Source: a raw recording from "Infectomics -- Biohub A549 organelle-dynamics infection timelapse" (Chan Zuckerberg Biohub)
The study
Live A549 human lung adenocarcinoma cells carrying a fluorescent organelle reporter are filmed by light-sheet fluorescence and label-free microscopy, uninfected or after Zika or dengue virus infection.

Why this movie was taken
It is one of 12 dengue fields (MOI 5, wells C2 and C4) in a collection that also has 12 uninfected and 6 Zika fields; it was not chosen for what it shows. Top panel: fluorescence, green = G3BP1, a cytosolic protein that gathers in stress granules. The listed viral sensor (magenta) shows only background in this well, so these cells appear to lack it; no channel reports which cells are infected. Bottom panel: label-free phase of the same field, one plane. 22 frames, 27.8 min apart, from 5 h to 14.73 h after infection (taking the archive's 'hours post perturbation' as the first frame); 0.190 µm per pixel. Fluorescence is a projection that may not span the cells' whole depth, reduced in size, gamma 0.7, fixed contrast; the brightest parts can saturate. Bleaching, drift and focus are uncorrected. Fields of one well may overlap.

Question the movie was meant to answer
Do G3BP1 distribution and cell appearance change over these hours after dengue virus is added, and if so, when and in which cells?

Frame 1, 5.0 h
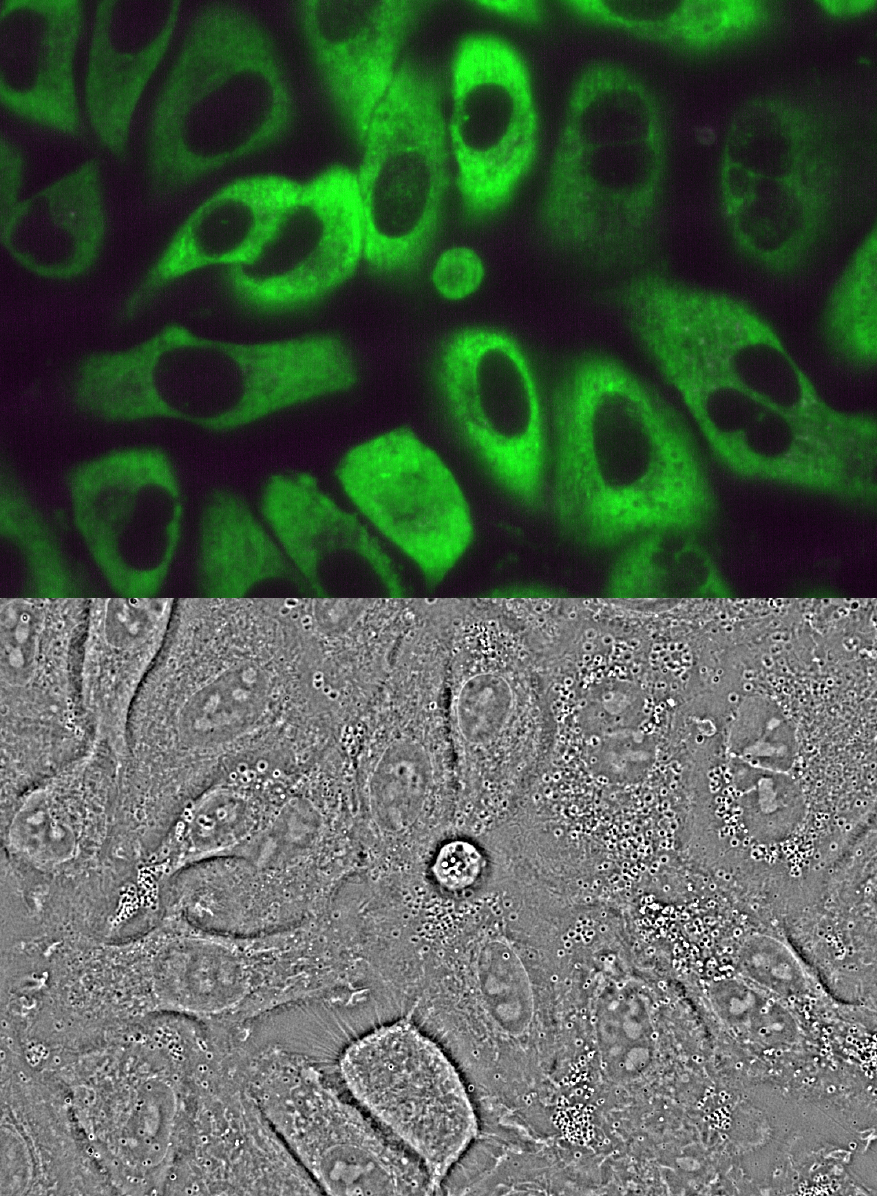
These are A549 lung epithelial cells, spread flat and each carrying tagged G3BP1, an RNA-binding protein that normally stays dissolved in the cytosol. In other work, when translation initiation stalls (for example through PKR or another eIF2α kinase), ribosome-free mRNA accumulates and G3BP1 condenses with it into stress granules. Dengue makes double-stranded RNA that could trigger this, yet flaviviruses are known to suppress granule assembly, so the movie asks whether, when and in which cells G3BP1 redistributes.

At 5 h the system looks unstressed. G3BP1 fills the cytoplasm diffusely and is excluded from the nuclei, with no convincing granules; its level varies widely between cells, probably from uneven reporter expression. Phase shows intact nuclei with prominent nucleoli, and clusters of refractile vesicles or lipid droplets in some cells. Several cells have two or lobed nuclei, a variation that need not be viral.

One cell has pulled in its edges, leaving retraction fibres, and G3BP1 spreads across its centre with no clear nuclear outline, so it is probably entering mitosis with its nuclear envelope broken down. A small, round, vacuolated body nearby is probably a dying cell or a fragment. Dengue may be entering or starting to replicate, but nothing here identifies infected cells.

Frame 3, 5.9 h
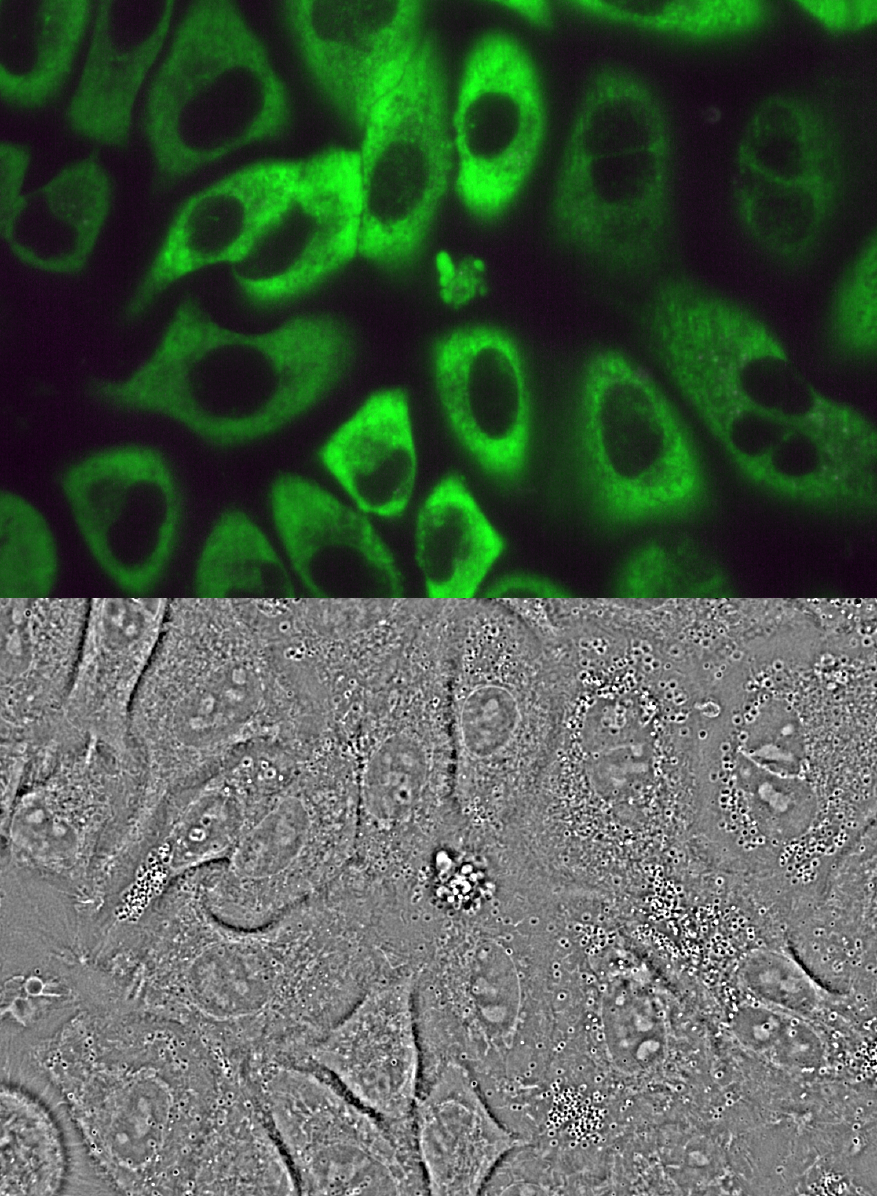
The cell suspected of entering mitosis has now divided, which confirms that reading. By 5.5 h it was in late anaphase or telophase: a cleavage furrow had pinched it into two lobes, G3BP1 was excluded from a compact region in each, presumably the segregated chromosomes, and both surfaces blebbed. Such blebbing is common in dividing cells, where actomyosin drives pressure on the cortex, and it was transient here. By 5.9 h both daughters had flattened into angular cells with G3BP1-poor nuclei, so their nuclear envelopes had re-formed and restored the compartment boundary. At least this cell, infected or not, could still complete division.

The small vacuolated body took the opposite course, breaking into blebs that did not resolve, which supports apoptosis or a dying fragment; its cause is unknown. At the field edge another cell has rounded up on retraction fibres with no clear nuclear exclusion of G3BP1, probably the next mitosis.

Elsewhere G3BP1 remains diffuse, with no convincing stress granules.

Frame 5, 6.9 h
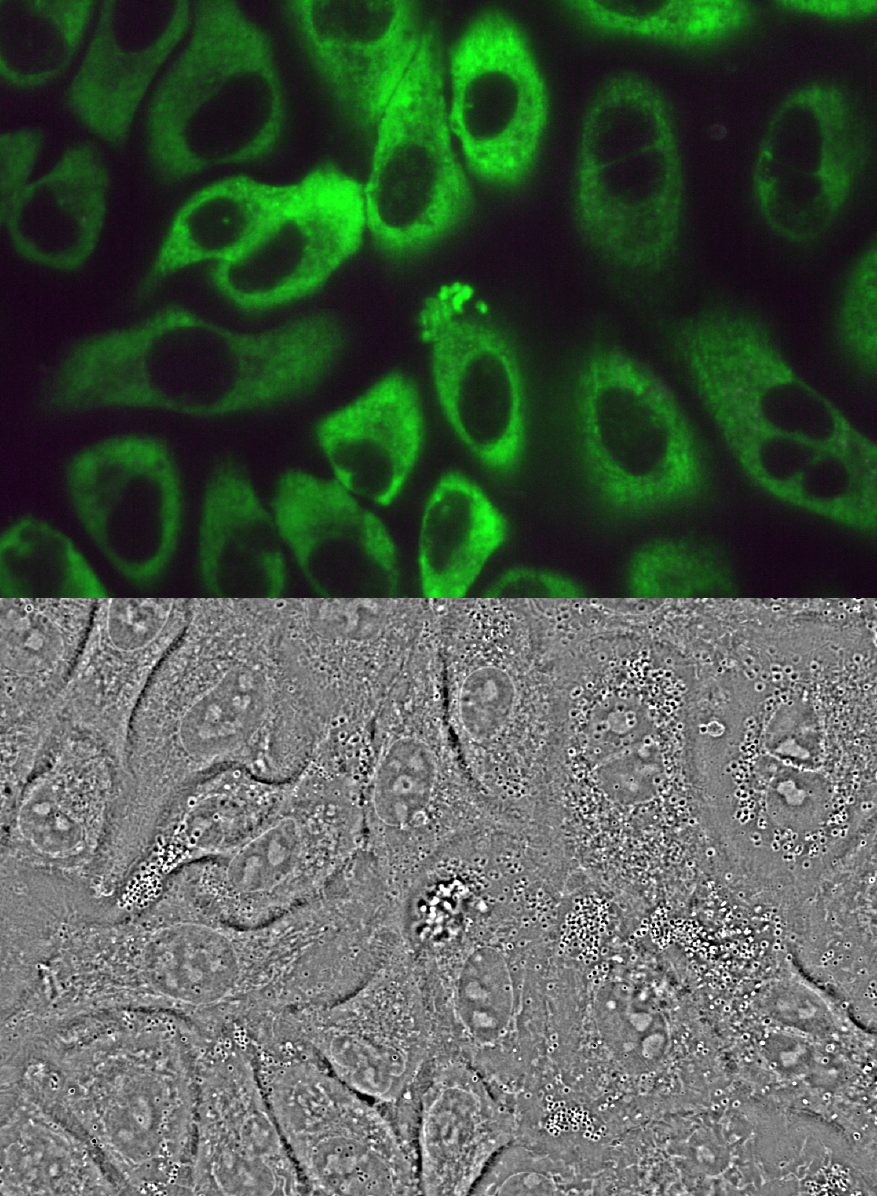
The cells are still behaving as unstressed, motile epithelium: G3BP1 stays dissolved in the cytoplasm with no convincing stress granules, giving no sign of a widespread translation block by 6.9 h. The lone speck over one nucleus is more likely a cytoplasmic infolding than a granule, since stress granules normally form as many cytoplasmic foci.

The two daughters have kept spreading, their angular outlines softening as adhesions presumably re-form. The rounded cell at the field edge has flattened too, and G3BP1 is again excluded from a nucleus-like area. That fits mitotic exit, but its division was not visible. A spindle-shaped cell has withdrawn its pointed tail and spread a broader front into the neighbouring gap.

The dying body has broken into more beads, and a living cell now reaches up to it. This may be contact, overlap or early engulfment; uptake is not shown. Its bright G3BP1 beads are blebs, not stress granules.

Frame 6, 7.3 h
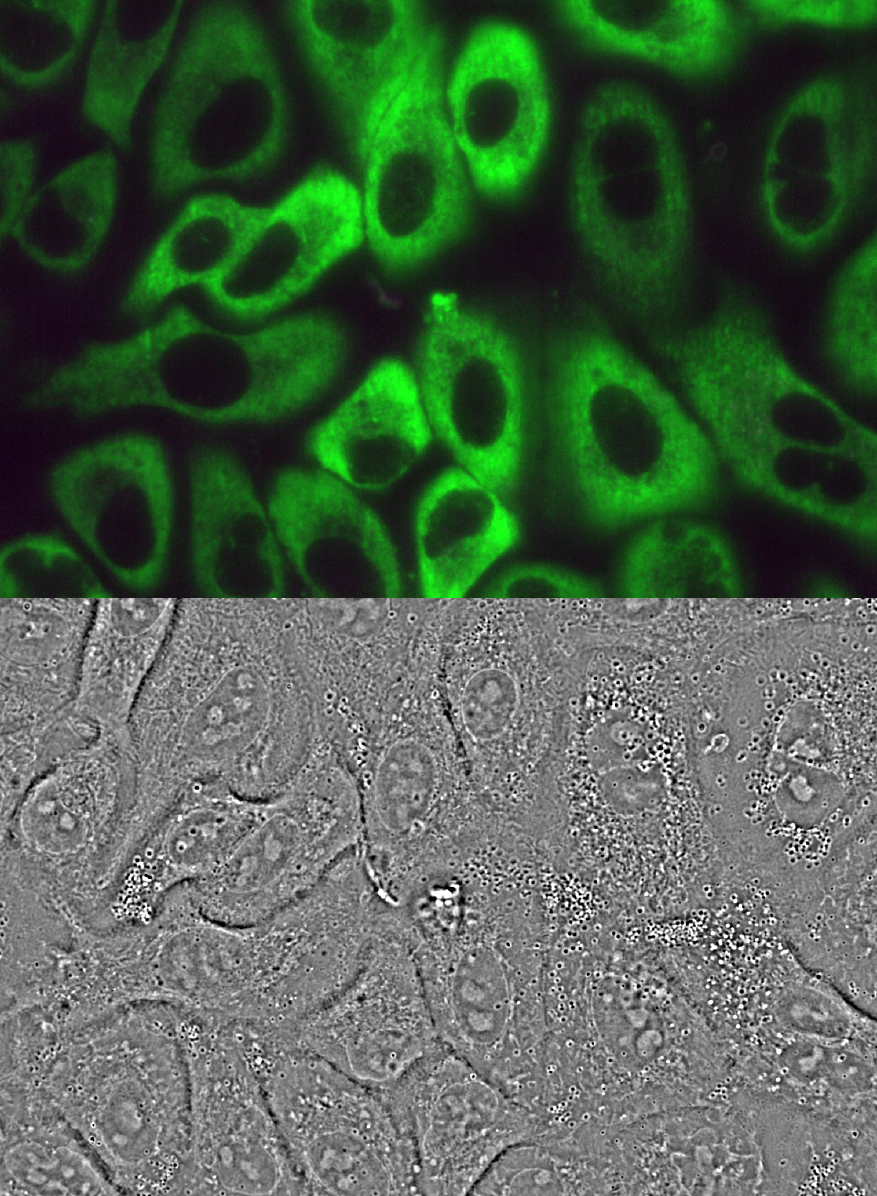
The cells still keep G3BP1 dissolved in the cytoplasm, with no convincing stress granules, so by 7.3 h there is still no sign of a broad translation block. The speck over one nucleus is now a faint short streak, which favours a fold in or over the nuclear envelope rather than a granule.

The main change is clearance of the dying body. Its spray of G3BP1-filled blebs has shrunk to a few beads at the tip of the neighbouring living cell, and its refractile mass in phase is smaller too. Efferocytosis by that epithelial neighbour is possible, but the blebs may also have lysed, detached or left the focal plane; no enclosed bead is clearly visible.

Living cells keep remodelling. In the bright pair, the smaller cell has shortened its vesicle-packed tail into a blunter end, consistent with actomyosin-driven retraction. The elongated cell bearing the beads now abuts a small angular neighbour across what was a gap, consistent with continued spreading.

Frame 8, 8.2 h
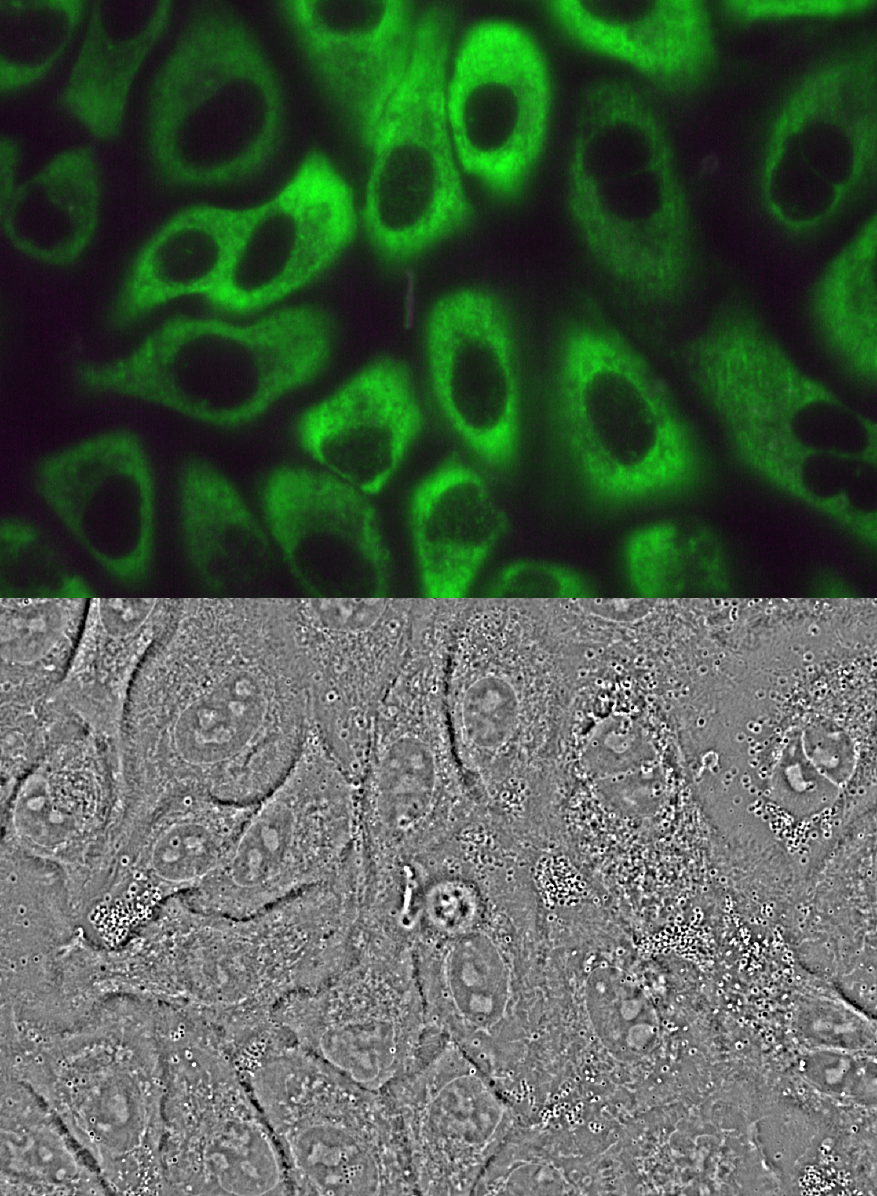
The cells still keep G3BP1 dissolved in the cytoplasm, without granules, at 8.2 h. This does not show that translation is running normally: in other work dengue represses host translation in hepatoma and A549 cells, and the infected hepatoma cells formed no detectable stress granules [PMC5225315].

The dying body has lost its tagged G3BP1: the last beads disappear by 7.8 h, yet phase still shows a compact, round, bead-filled remnant beside the living cell. The loss of G3BP1 signal therefore overstated its clearance. Its membranes may have leaked and released the protein, or the neighbour may have enclosed it, with acid then quenching the tag. The neighbour's G3BP1 shows no clear hole or cup around it, so uptake remains unproven.

Living cells stay motile. The spindle-shaped cell draws its long tail toward its body, probably by actomyosin contraction as rear adhesions release, while the larger cell of the bright pair extends a pointed end into the gap. In a binucleate cell, the two nuclei turn from stacked to more side by side, probably moved by microtubule motors or cytoskeletal flow. None of this separates infected from uninfected cells.

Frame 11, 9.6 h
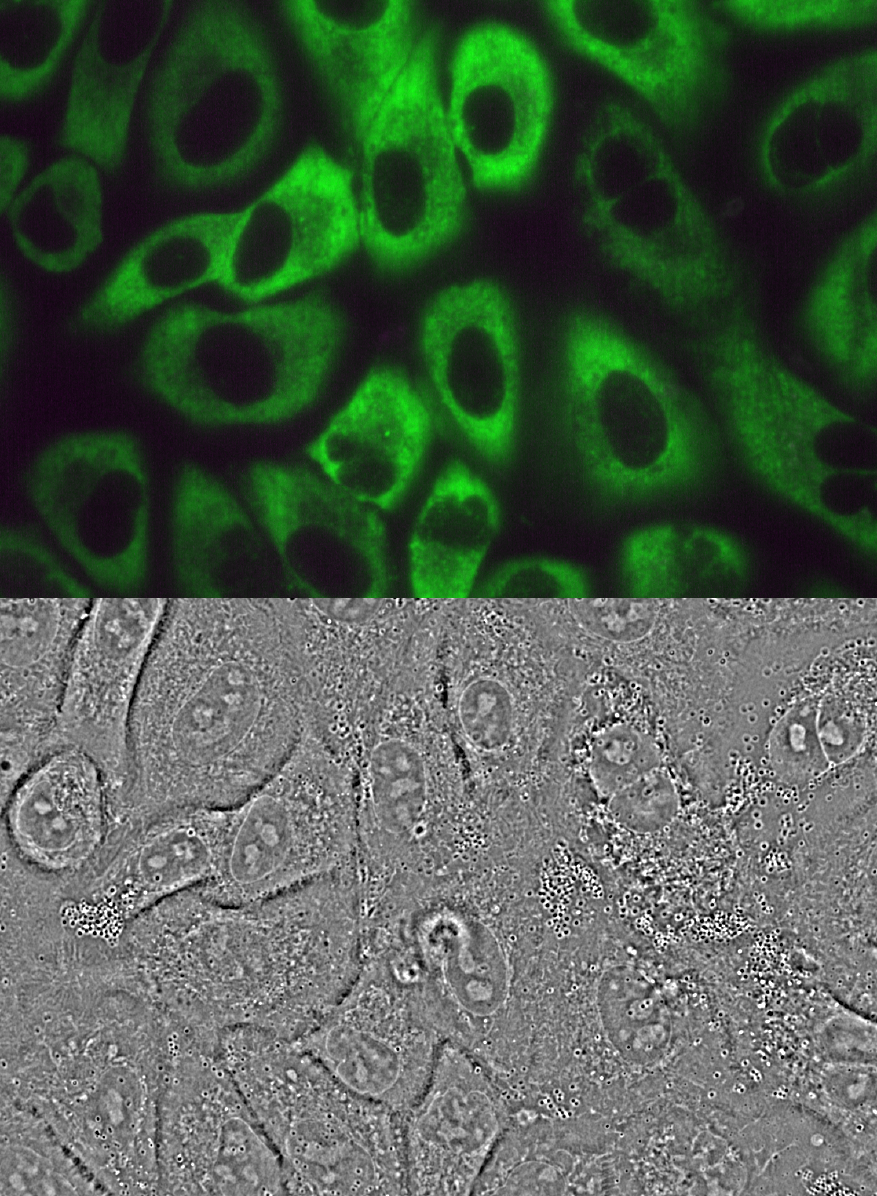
The cells remain mostly unstressed, with G3BP1 still diffuse in the cytoplasm. At 9.6 h a few tiny puncta appear, most clearly one in the small angular cell, but they are too sparse and isolated to call a stress-granule response, and sharper focus could contribute.

Mechanical remodelling dominates instead. The spindle-shaped cell loses most of its long tail by 8.7 h and then rounds more slowly into an ovoid, as expected when rear adhesions release under actomyosin tension. The angular cell's nucleus becomes deeply lobed as G3BP1-filled cytoplasm pushes into its outline. Its lower neighbour's nucleus indents, rounds, then indents again, so this probably reflects reversible cytoskeletal deformation rather than fragmentation.

A cell at the field edge progressively rounds, yet keeps nucleoli and nuclear exclusion of G3BP1; it may be preparing for mitosis or merely retracting.

The dying remnant now overlaps its neighbour's nucleus in phase, but G3BP1 shows no matching void, so it may lie on top; engulfment remains unproven.

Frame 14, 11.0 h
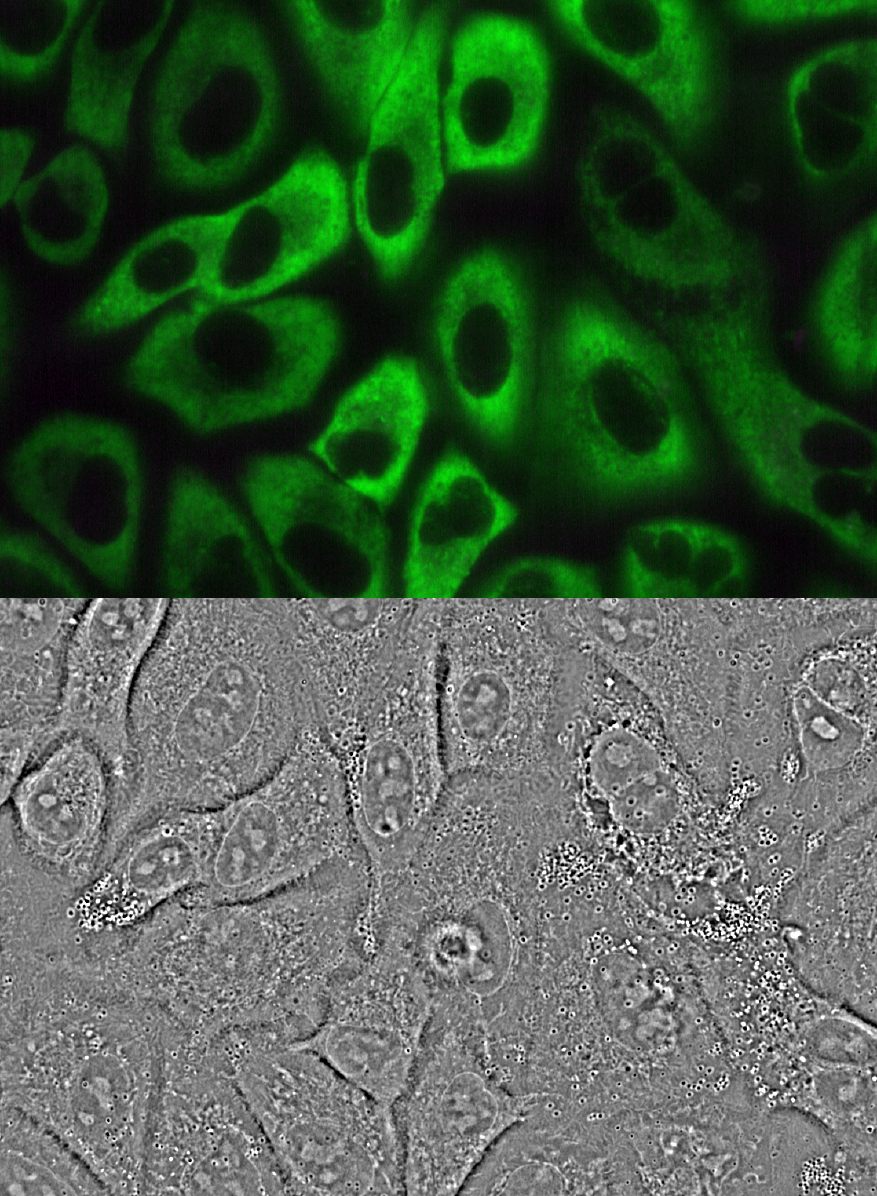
The cells keep G3BP1 dissolved in the cytoplasm, and the few puncta of 9.6 h have not grown into a stress-granule response: the angular cell's spot is faint by 10.6 h and no longer distinct at 11.0 h. G3BP1 reports granules rather than translation itself, so a granule-free translation block would look the same.

The rounded cell near the field edge re-spreads into an angular shape without dividing, so its earlier rounding was reversible retraction, not mitotic entry. The tall cell above the central gap draws in one side and tapers into a vesicle-laden tail, probably by actomyosin contraction with persistent rear adhesion. The angular cell's nucleus regains a smoother outline while its neighbour's stays indented, favouring reversible deformation over fragmentation.

In the dim binucleate cell, refractile vesicles bunch beside the nuclei and at the far end, where small G3BP1-poor holes appear; these are probably droplets or vacuoles excluding cytosol, and need not be viral.

The dying remnant compacts over its neighbour's nucleus, still without a G3BP1 void, so engulfment remains unproven.

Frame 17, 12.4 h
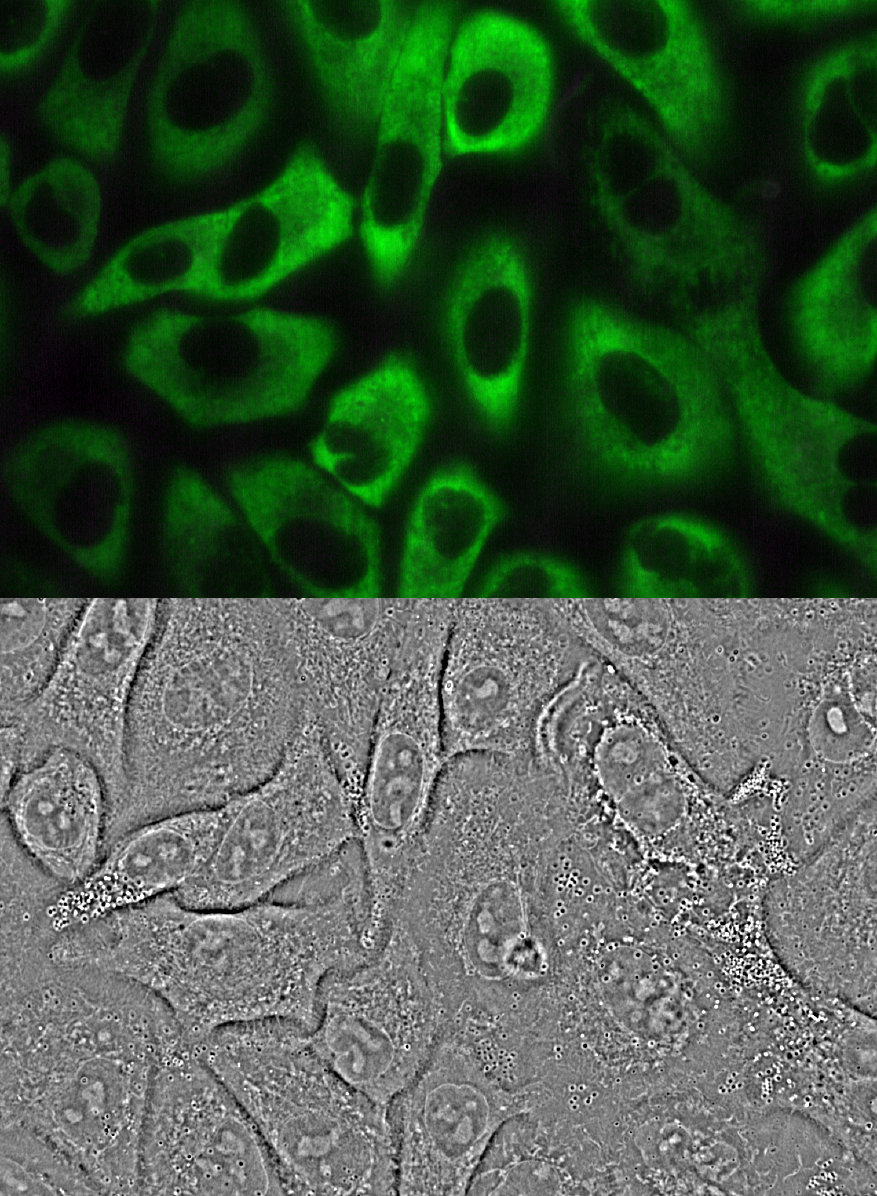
The cells still hold G3BP1 in solution at 12.4 h, so no stress-granule response has begun. One tiny spot recurs in the angular cell, clearest at 11.5 to 11.9 h, but it neither grows nor multiplies as such a response should.

Nuclear shape changes have traded places. The angular cell's nucleus smooths at 11.5 h, then is deeply indented by a G3BP1-filled fold, while its lower neighbour's lobed nucleus becomes rounder, which further supports reversible cytoskeletal deformation.

The dim binucleate cell opens a lens-shaped, G3BP1-poor compartment, about 20 µm long and sharply outlined in phase, at its vesicle-packed end by 11.9 h; at 12.4 h it is less distinct. This could be a vacuole or a gap between thin cell processes. The curved lines along the cell's flank at 12.4 h are probably a drifting fibre that also glows in the sensor channel, not membrane ruffles.

Beside it, a field-edge cell advances a rounded front while the refractile vesicles crowd into a narrower strip along it, probably displaced as their own cell yields space. The dying remnant shrinks and shifts across its neighbour's nucleus to the opposite rim, still without a G3BP1 void; surface transport or movement inside an endosomal compartment could each do this. None of this identifies infection.

